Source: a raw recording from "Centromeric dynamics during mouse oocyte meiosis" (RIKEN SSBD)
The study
The collection holds confocal time-lapses on SUMO, PIAS ligases, Sgo2 and PP2A at centromeres, and on centromeric cohesion, in mouse oocytes. Other movies in this set express PIAS1 fused to CENP-C, or a dominant-negative PIAS1 (C350S) with or without CENP-C.

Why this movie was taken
It is one of several recordings of oocytes expressing mNeonGreen-CENP-C without PIAS1, probably the comparison for the PIAS1 fusions, though the record does not say so. Green is the CENP-C fusion (CENP-C is a centromere protein); magenta is H2B-mCherry, marking chromosomes. There is a single fluorescence panel, a maximum projection of 10 planes 2.7 µm apart, so depth is lost and objects at different heights can overlap. Field 30 µm, 0.068 µm per pixel; 41 frames about 20.1 min apart, 0 to 802.3 min. The stage at the first frame is not recorded, and no stimulus or drug time is given. Twenty-one frames are missing and black, so events can fall in gaps. Whole-field jumps are probably re-centring. Contrast is fixed per channel for this movie, images are smoothed (gamma 0.8), and bleaching is uncorrected.

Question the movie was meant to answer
In an oocyte expressing CENP-C alone, where is the green signal and how do the chromosomes behave over time?

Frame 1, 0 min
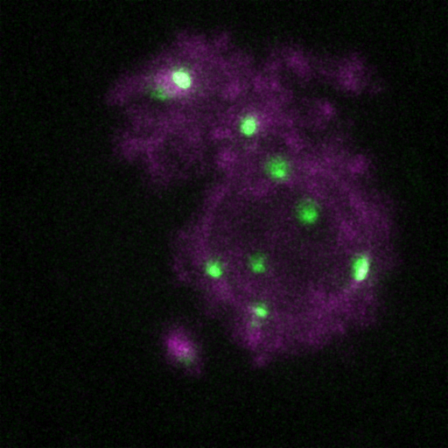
The system is a mouse oocyte in meiosis I. Its 20 bivalents, each a pair of homologous chromosomes held together by crossovers and cohesin, carry 40 pairs of sister centromeres. CENP-C normally binds centromeric chromatin and anchors the kinetochore. In other work, oocytes stay in prophase with Cdk1 held low by cAMP; on release the nuclear envelope breaks down, chromosomes condense and align on a spindle, and separase cuts arm cohesin while Sgo2-PP2A protects it at centromeres. Here mNeonGreen-CENP-C without PIAS1 probably tests whether the fusion's centromere-targeting part alone leaves that sequence intact.

The oocyte appears to be in prophase, at the germinal vesicle stage. H2B marks diffuse, uncondensed chromatin, with no separate bivalents, partly wrapped around an H2B-poor space about 9 µm wide, probably the nucleolus. CENP-C is concentrated in roughly eight or nine foci, far fewer than 40, so centromeres are probably clustered, as in chromocenters, though projection may also merge them. Some foci are compact and overlap H2B; others are rounder, softer and over H2B-poor areas, so they could be centromeres on the nucleolar surface or non-centromeric bodies of excess CENP-C. One dense chromatin mass apart from the rest carries little CENP-C. The envelope itself is unlabelled, so its integrity is inferred.

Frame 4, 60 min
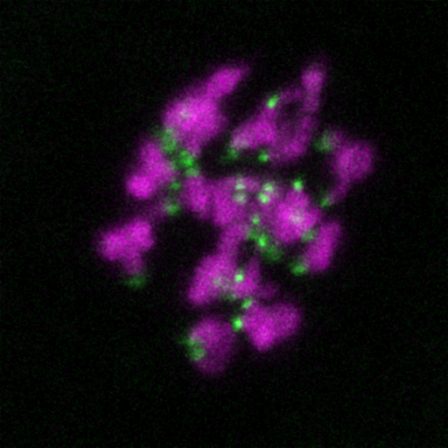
The oocyte has left prophase arrest and entered meiosis I. H2B chromatin has compacted from a diffuse haze into bright, separate blocks, probably single bivalents and touching groups of them, and chromosomes now cross the former nucleolar space. Rising Cdk1 activity probably drove this by activating condensin and dismantling the nucleolus and envelope, though envelope breakdown is inferred and its moment falls in the gap. The chromosomes are still scattered with no plate, which fits early prometaphase I.

The centromeres have declustered: the few large CENP-C foci have become roughly 25 to 30 smaller, mostly dimmer ones, many at chromatin edges, as expected for telocentric mouse chromosomes. Some lie in pairs about 0.7 to 1 µm apart, either sister centromeres or neighbours. No large round bodies remain, so the earlier soft foci were more likely clustered centromeres than excess CENP-C, although such bodies could also dissolve at entry. CENP-C expression has not blocked condensation or dispersal.

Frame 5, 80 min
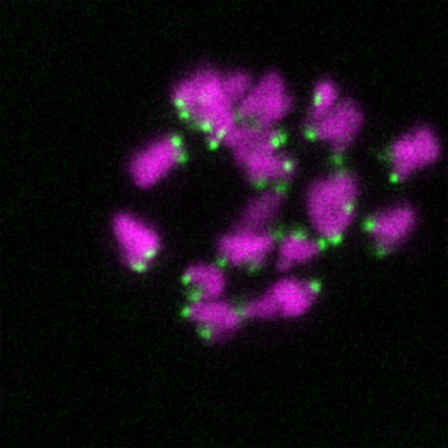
The oocyte is moving through early prometaphase I, and its chromosomes are resolving into individual bivalents. H2B chromatin has shortened from irregular, connected blocks into smoother, compact bodies with dark gaps between many of them, as expected from continued condensin activity. There is still no plate.

CENP-C foci are crisper and now number about 35, almost all at chromatin edges. A weak, even CENP-C signal also covers the arms, well above the level off the chromatin, so some of the fusion probably binds chromatin outside centromeres; bleed-through from H2B could add to it. Several isolated bodies carry two foci about 1 to 2 µm apart, so each is probably one bivalent with two homologous centromeres, each focus an unresolved sister pair. That makes homologues a likely reading of some of the earlier pairs. The two foci often share one end or side rather than facing opposite poles, so these bivalents are probably not yet bioriented and stretched.

Some peripheral bivalents turn their centromeres toward a chromatin-poor interior. In other oocytes, an assembling spindle pushes chromosomes outward this way; microtubules are unlabelled, so that is a guess here.

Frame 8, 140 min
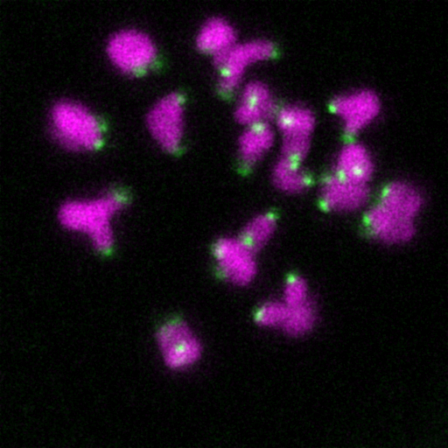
The oocyte is still in prometaphase I, and its bivalents have moved apart and begun to be pulled on unevenly. The chromosome set has widened from about 22 by 19 to 25 by 24 µm, and gaps now separate most of the roughly 17 to 18 H2B bodies I can distinguish, close to the expected 20. There is no plate.

Several bivalents are now Y- or V-shaped, with a CENP-C focus on each prong tip 2.3 to 4 µm apart, while others keep theirs about 1.3 µm apart. Homologous centromeres have probably begun to separate under microtubule forces, with arms held by crossovers and cohesin. Most foci remain single, so sister centromeres probably stay together.

On outlying bivalents centromeres mostly face inward and arms outward, strengthening the earlier spindle guess. In other mouse oocytes, this pattern forms a ring-like prometaphase belt around the spindle. Few bivalents look fully bioriented, though tilt could hide stretch.

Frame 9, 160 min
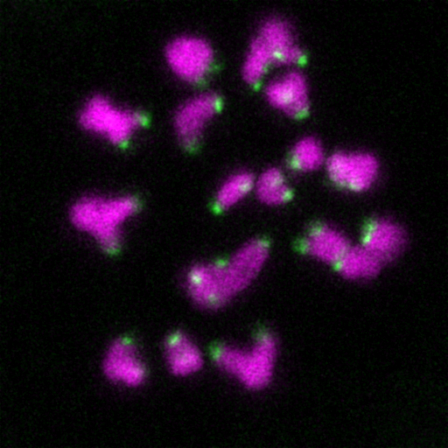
The oocyte is still in prometaphase I, and its bivalents are being moved and reoriented without yet gathering into a plate. The set still spans roughly 23 by 25 µm, so the outward spread has levelled off, while the crowded inner bivalents have separated and changed neighbours. Microtubule attachments are probably forming and turning over, but no spindle marker shows this.

One outlying bivalent has opened its CENP-C pair from about 1.4 to 2.1 µm and become more Y-shaped, consistent with rising pull on homologous centromeres. Other splayed bivalents hold at 3.2 to 3.9 µm, so arm links still resist that force. Outer centromeres still mostly face inward, supporting the prometaphase-belt reading.

Two compact bodies now lie where one outlying body was, each with one clear focus and paler CENP-C signal. They are more likely two bivalents, one previously overlapped or outside the imaged depth, than separated homologues, but the 20-min step cannot settle this.

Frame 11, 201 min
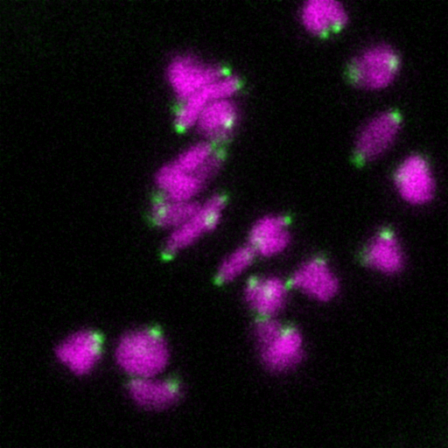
The oocyte is entering mid-prometaphase I: some bivalents are biorienting and gathering into a loose row, while others remain scattered. In the row, several bivalents have become straight rods with CENP-C at opposite ends, about 4.9 to 5.4 µm apart, compared with 2 to 4 µm before. At least four to five lie roughly parallel, including one outside the row. This shared tilt suggests a common bipolar spindle axis, with homologous centromeres pulled toward opposite poles, although the spindle is unlabelled and overlap makes some pairings uncertain.

Continuous H2B joins the paired foci, so crossovers and arm cohesin are probably still resisting the pull; this is tension, not anaphase. About eight bivalents still lie on either side of the row. Several keep both centromeres together and facing inward, so they are probably not yet bioriented, and the set still spans at least 25 µm.

Because alignment began within a 40-min gap, its order is unseen. CENP-C alone is compatible with early biorientation.

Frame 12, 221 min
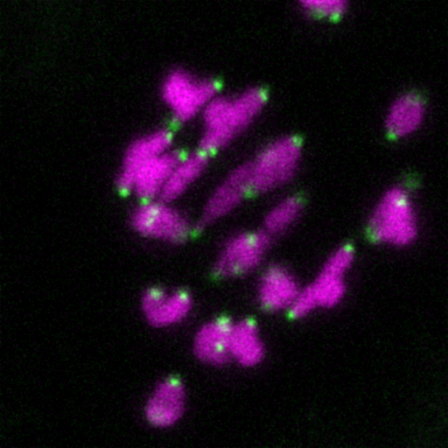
The oocyte is in mid-prometaphase I, and biorientation is spreading to more bivalents while their alignment stays loose. About seven to nine bivalents or overlapping pairs are now stretched at a similar tilt, with CENP-C at opposite tips roughly 4 to 6 µm apart. One near the end of the row, with foci about 2.7 µm apart before, has probably become the rod now spanning 5.8 µm. Its central bulge is probably arm chromatin held by a crossover while microtubules pull the homologous centromeres apart.

The row crosses the rods' long axis, as a forming metaphase plate would, but neighbouring rods remain staggered by several micrometres along that axis. Their poleward forces have probably not yet balanced. Two apparent rods 7.6 to 9 µm long carry extra foci, so they are more likely overlapping bivalents than extreme stretch.

On the near side of the row, a U-shaped bivalent still turns both centromeres inward, 1.9 µm apart, and other outliers remain out to the field edge. Homologue links are evidently holding; nothing suggests anaphase.

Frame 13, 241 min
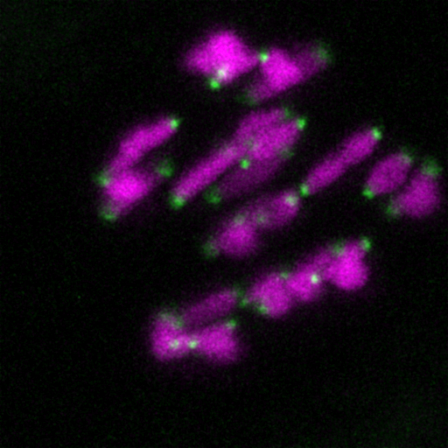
The oocyte is still in mid-prometaphase I, and more of its bivalents are bioriented, although they have not yet aligned into one plate. About nine or ten, including overlapping ones, now point their CENP-C-marked tips along nearly the same axis. The two clearest rods span about 6 µm, while two shorter neighbours at one edge span 3.4 to 3.8 µm and are also turned along it. Kinetochores on homologous centromeres have therefore probably captured microtubules from opposite poles, with shorter bivalents under less pull or tilted in depth.

Congression lags behind orientation. The set has tightened from at least 29 µm, when the field edge cut one outlier, to about 22 µm along that axis. The isolated outliers on both sides are no longer where they were. They have probably been drawn in, since no body is now cut by the field edge and the total H2B area has not fallen, but the 20-min step leaves their identities uncertain. A few bodies at either end still keep CENP-C foci close together, so some bivalents may not be bioriented. H2B remains continuous between the tips of the clear rods, which argues against homologue separation.

The weak CENP-C signal over the arms has faded to about a third of its level at 80 min, although H2B is little changed and the brightest foci are nearly as bright. The fusion has probably become more confined to centromeres, as its loose chromatin-bound pool declined.

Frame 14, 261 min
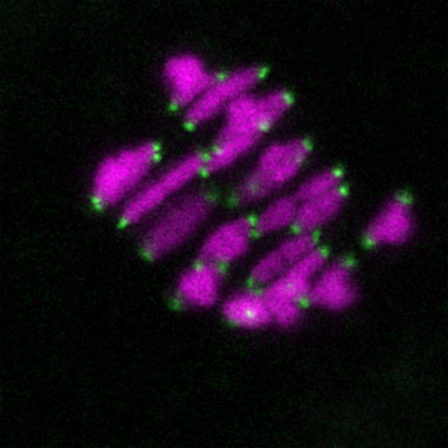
Biorientation is now nearly complete and congression is catching up, so the oocyte has reached late prometaphase I without a single plate. About 14 or 15 of the H2B bodies, including overlapping ones, lie nearly parallel with CENP-C at opposite ends. The clearest rods span about 6 to 7 µm and shorter, thicker ones about 4 µm, so homologous centromeres are probably under opposing pull. Two bivalents at the margins bulge their arms outward while their centromeres lie along the shared axis.

The set has shortened by several micrometres along that axis, to about 17 µm, still over twice a rod's length. Many bivalents form two staggered tiers, with centromeres from one abutting those of the other. These are not separating homologues: rods in both tiers keep CENP-C at both ends and continuous H2B between.

One broad body has doublet foci about 0.6 µm apart at each end, either resolved sister centromeres or two overlapping bivalents; its width favours overlap.

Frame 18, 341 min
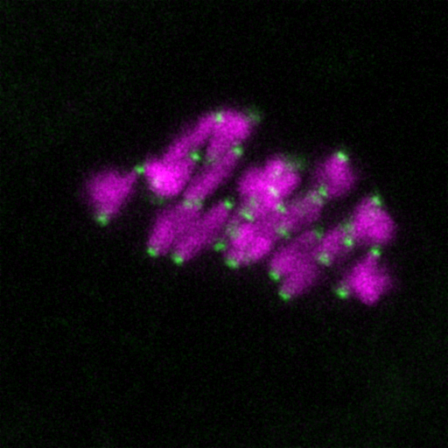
The oocyte remains in late prometaphase I, with congression advancing slowly: its bivalents have packed closer, from roughly 17 to 15 µm along their shared axis, but still have no single plate. The staggered tiers persist, with inner centromeres of one tier meeting those of the other. Opposing poleward forces are probably still balancing.

The clearest rods now span about 5 µm between CENP-C tips rather than 6 to 7 µm, and several marginal bivalents only 2.6 to 4 µm. This could mean lower tension or recoiling chromatin, but a spindle tilted in depth would also shorten projected lengths, and overlap at the centre blurs pairings. Two marginal bivalents still bulge their arms outward.

Several CENP-C foci look like short bars, just under 1 µm long, lying across the axis. These are probably sister centromeres side by side facing one pole, as meiosis I requires, though overlapping neighbours are possible. H2B still joins the tips of the clear rods, so anaphase has not begun; events within this 80-min gap are unseen.

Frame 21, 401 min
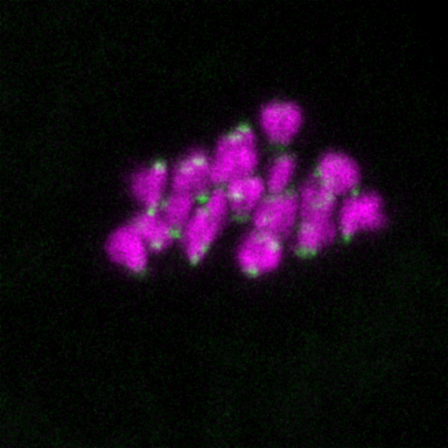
The oocyte is still held in late prometaphase I, and its bivalents are turning together without settling into one plate. The rods' shared axis has rotated by about 20°, mostly in the last 40 min, so the unlabelled spindle, or the whole oocyte, has probably turned. The row has narrowed from about 20 to 17 µm across that axis, but along it the set still spans roughly 15 µm, or 13.5 µm without one outlier. That bivalent lies beyond the row, apparently near its position at 361 min, when it carried CENP-C at both ends. Only its inner focus is clear now, the other perhaps hidden in depth.

The clearest rod spans nearly 5 µm, but many bodies look shorter, rounder and H2B-brighter, with CENP-C overlying chromatin. This fits rods tilting in depth, supporting the earlier alternative to lost tension. CENP-C foci are dimmer, possibly from bleaching or depth, so centromere loss cannot be inferred. Homologues have not separated into two sets, so the oocyte shows no anaphase I.

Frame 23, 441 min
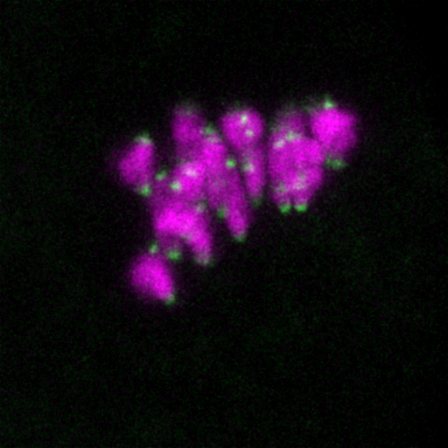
The oocyte is still in late prometaphase I. Its bioriented bivalents are reorienting together and pulling closer along the spindle axis, but not into a level plate. Their shared axis has turned by roughly 30° and the set has shortened along it from about 15 to 13 µm, while its width, about 17 µm, has hardly changed. The turn probably reflects rotation of the unlabelled spindle or of the oocyte, and the shortening further congression.

The bivalents at one end of the row sit several micrometres nearer one pole than those at the other. One now lies beyond the row on the opposite side from the earlier outlier, with CENP-C at both ends, 3.5 µm apart; it is bioriented but off-centre. The earlier outlier has probably rejoined the row, though overlap hides its identity.

The clearest rod still spans about 5 µm between CENP-C foci with continuous H2B, so homologues remain joined. A broad body has two foci 1 µm apart at each end, more likely overlapping bivalents than split sister centromeres. Meiotic entry fell somewhere between 0 and 60 min, so this is about 6.3 to 7.4 h later. In another mouse study metaphase I comes around 6 h and anaphase I around 8 h after envelope breakdown [PMC12436617], so absence of anaphase is not yet a clear delay.

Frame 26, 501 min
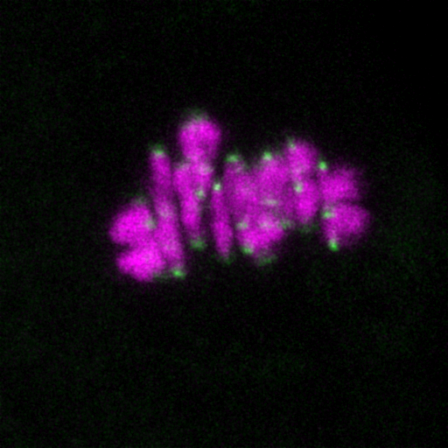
The oocyte is levelling its row into a plate-like arrangement, so it is probably nearing metaphase I, though alignment is still incomplete. The bivalents at one end no longer sit far nearer one pole: the offset between the two ends has fallen from about 4 to 2 µm, and the set has tightened along the rods' axis from roughly 13 to 11 µm. The levelling continued across the whole interval. The off-centre bivalent has probably been drawn into the row, as opposing poleward forces come closer to balance.

Two apparent rods over 8 µm long carry CENP-C partway along, so they are probably bivalents stacked end to end. Paired bodies at both margins bulge their arms outward. They resemble separated homologues, but at one margin CENP-C lies by the cleft as well as near the outer ends, favouring two stacked bivalents. The clearest single rod still spans nearly 5 µm with continuous H2B. Arm cohesion therefore probably holds, and anaphase I is not evident about 7.3 to 8.4 h after meiotic entry.

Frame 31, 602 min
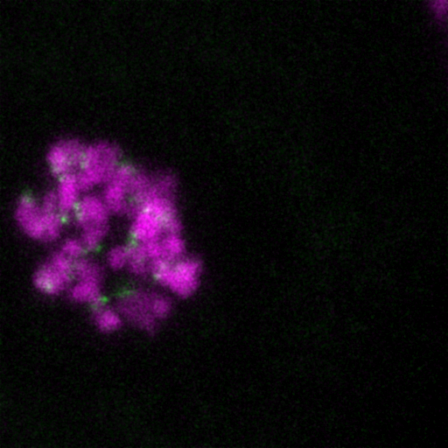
The oocyte has probably completed anaphase I in the unseen 100 min and is now in early meiosis II, about 9 to 10 h after meiotic entry. In another mouse study anaphase I comes around 8 h after envelope breakdown [PMC12436617], which falls inside this gap. The row of stretched bivalents is gone. In its place, H2B marks a rosette about 13 µm across, made of shorter lobes and some V-shaped bodies, with roughly 70% of the earlier plate's total H2B signal, as expected if some of the chromatin has left. A separate H2B mass lies over 20 µm away, cut off by the field edge, and is probably first polar body chromatin. Separase would have cut arm cohesin, sending homologues apart while Sgo2-PP2A kept sisters joined.

CENP-C remains on chromatin as faint foci, several facing chromatin-poor gaps inside the rosette, as when dyads gather around a new spindle. No plate has formed.

The rosette could instead be a metaphase I plate seen end-on, with the distant mass a stray chromosome; the lost rods alone cannot exclude this, and the H2B loss argues against it only moderately. Dimmer CENP-C may reflect bleaching or depth, or sister centromeres beginning to resolve, so that each focus holds half a pair's signal. If homologues did segregate, CENP-C alone did not block anaphase I.

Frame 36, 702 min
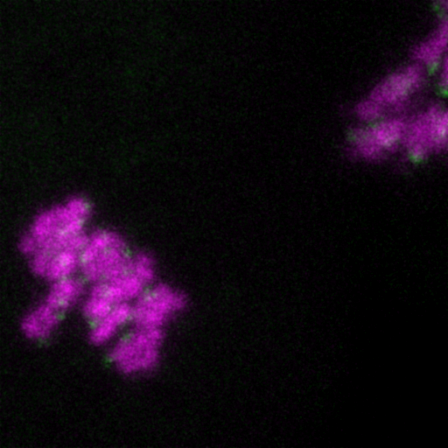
The oocyte's retained chromosomes are gathering into a loose plate, most likely late prometaphase II. The rosette became two blocks split by a cleft about 1 µm wide by 642 min, then by 702 min one ragged row about 13 µm long. The blocks came back together, so the cleft was not anaphase. Attachment to a new spindle is probable but unlabelled.

The distant mass now shows several compact chromosomes with CENP-C foci. Its nearest visible edge is about 15 µm from the retained set, against 21 µm when only a corner was in view. This strengthens the reading that homologues segregated, with one set probably in the first polar body, and weakens the end-on metaphase I alternative.

At 642 min CENP-C foci in the retained set were small and crisp, roughly 32 to 37 of them and some 0.7 to 1 µm apart. That approaches the 40 expected if 20 dyads show their sister centromeres separately, still held by protected cohesin, though neighbours could mimic pairs. The blur at 602 min was therefore partly depth, but the foci were no brighter at 642 min and dimmer at 702 min, so depth does not account for the whole loss of brightness since meiosis I. A stray body without clear CENP-C then has probably joined the row, or left the imaged depth. One rod still projects beyond the row, so alignment is incomplete.

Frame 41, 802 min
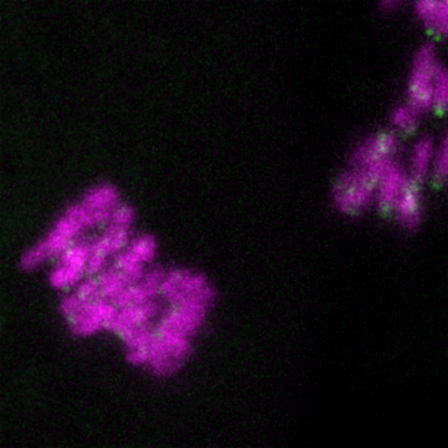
The oocyte's retained chromosomes are still adjusting in what is probably late prometaphase II, and they have not separated into two sets. By 782 min the row had loosened, with one H2B body lying apart on the side facing the distant set. Within 20 min that body appeared to rejoin, leaving a continuous but uneven row roughly 7 to 9 µm across. Unlabelled spindle microtubules are probably still congressing the dyads, though projection could mimic the rejoining.

Many CENP-C foci lie inside the row, some lining chromatin-poor gaps, with rod-like H2B arms reaching outward. This suits dyads held together at their centromeres, with no sign of anaphase II. In other mouse oocytes, Emi2 keeps the APC/C inhibited at metaphase II.

The probable polar body chromosomes remain condensed, one with foci 0.7 µm apart, probably sisters. They now lie nearer, with the gap between sets down from about 15 to 10 µm. Their CENP-C foci are brighter than those of the retained set at 782 and 802 min, but were dimmer at 702 min, so changing depth is a likelier cause than unequal CENP-C retention. Cytokinesis remains inferred, but CENP-C alone appears compatible with homologue segregation without premature sister separation.

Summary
Kinetochores on CENP-C-marked centromeres let microtubules pull homologues apart, while crossovers and arm cohesin resist until separase acts. The microtubules and these regulators are unlabelled here, so their roles come from other work. At 0 min the oocyte was probably in prophase, with diffuse chromatin and clustered centromeres. By 60 min it had entered meiosis I: chromatin had condensed and centromeres had dispersed. Bivalents spread out by 140–160 min, many with centromeres facing inward. From 201 min they stretched along a shared axis with CENP-C at opposite ends. Most were bioriented by 261 min, but they lay in staggered tiers that levelled into a plate-like row only by 501 min. Homologues probably segregated between 501 and 602 min, in frames that are missing. By 602 min there were two distant chromosome sets, probably egg and first polar body, and the retained set carried less H2B than the earlier plate. The retained set then gathered into an uneven row, and no sister separation was seen by 802 min.

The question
The movie answers it partly. CENP-C signal is mainly centromeric: it forms clustered foci at 0 min and then discrete foci at chromosome tips, bright from 80 to 341 min. A weak signal over the arms, strongest at 80 min, falls to about a third by 241 min. Chromosomes condense, biorient and congress slowly (60–501 min), and homologues stay joined meanwhile. They probably then segregate, as 602, 702 and 802 min suggest, without evident premature sister separation. Anaphase itself is unseen, and polar body extrusion and the spindle are inferred. Projection hides pairings and tilt. Among three other oocytes expressing CENP-C alone, two appear to reach meiosis II, but one still holds rod-shaped bodies with CENP-C at both ends in a single set at 873 min. Without an uninjected control, this cannot show that CENP-C expression has no effect.

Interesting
1. Biorientation preceded alignment by about 4 h: bivalents were mostly bioriented at 261 min, but the two ends of the row were still about 4 µm out of level at 441 min and about 2 µm at 501 min. Balancing poleward forces may be the slow step. The order is fairly certain, though its cause is not. Tracking kinetochores in 3D with labelled microtubules, in oocytes with and without the fusion, would test this.

2. The clearest bivalents shortened from 6–7 µm between CENP-C foci at 261 min to about 5 µm from 341 min. Pull may have eased as the spindle matured, but tilt could explain it, so confidence is low. Measuring 3D distances, and relaxation after brief microtubule depolymerisation, would separate these.

3. The weak CENP-C signal over chromosome arms fades between 80 and 241 min while H2B and the brightest foci change little. The same fall occurs in three other CENP-C oocytes, more strongly in two of them, so general bleaching or H2B bleed-through is an unlikely sole cause. Excess fusion may bind chromatin loosely after meiotic entry and then be released. The fade is fairly certain, its cause is not. Oocytes with H2B-mCherry alone, and a CENP-C mutant that cannot bind centromeric nucleosomes, would test it.

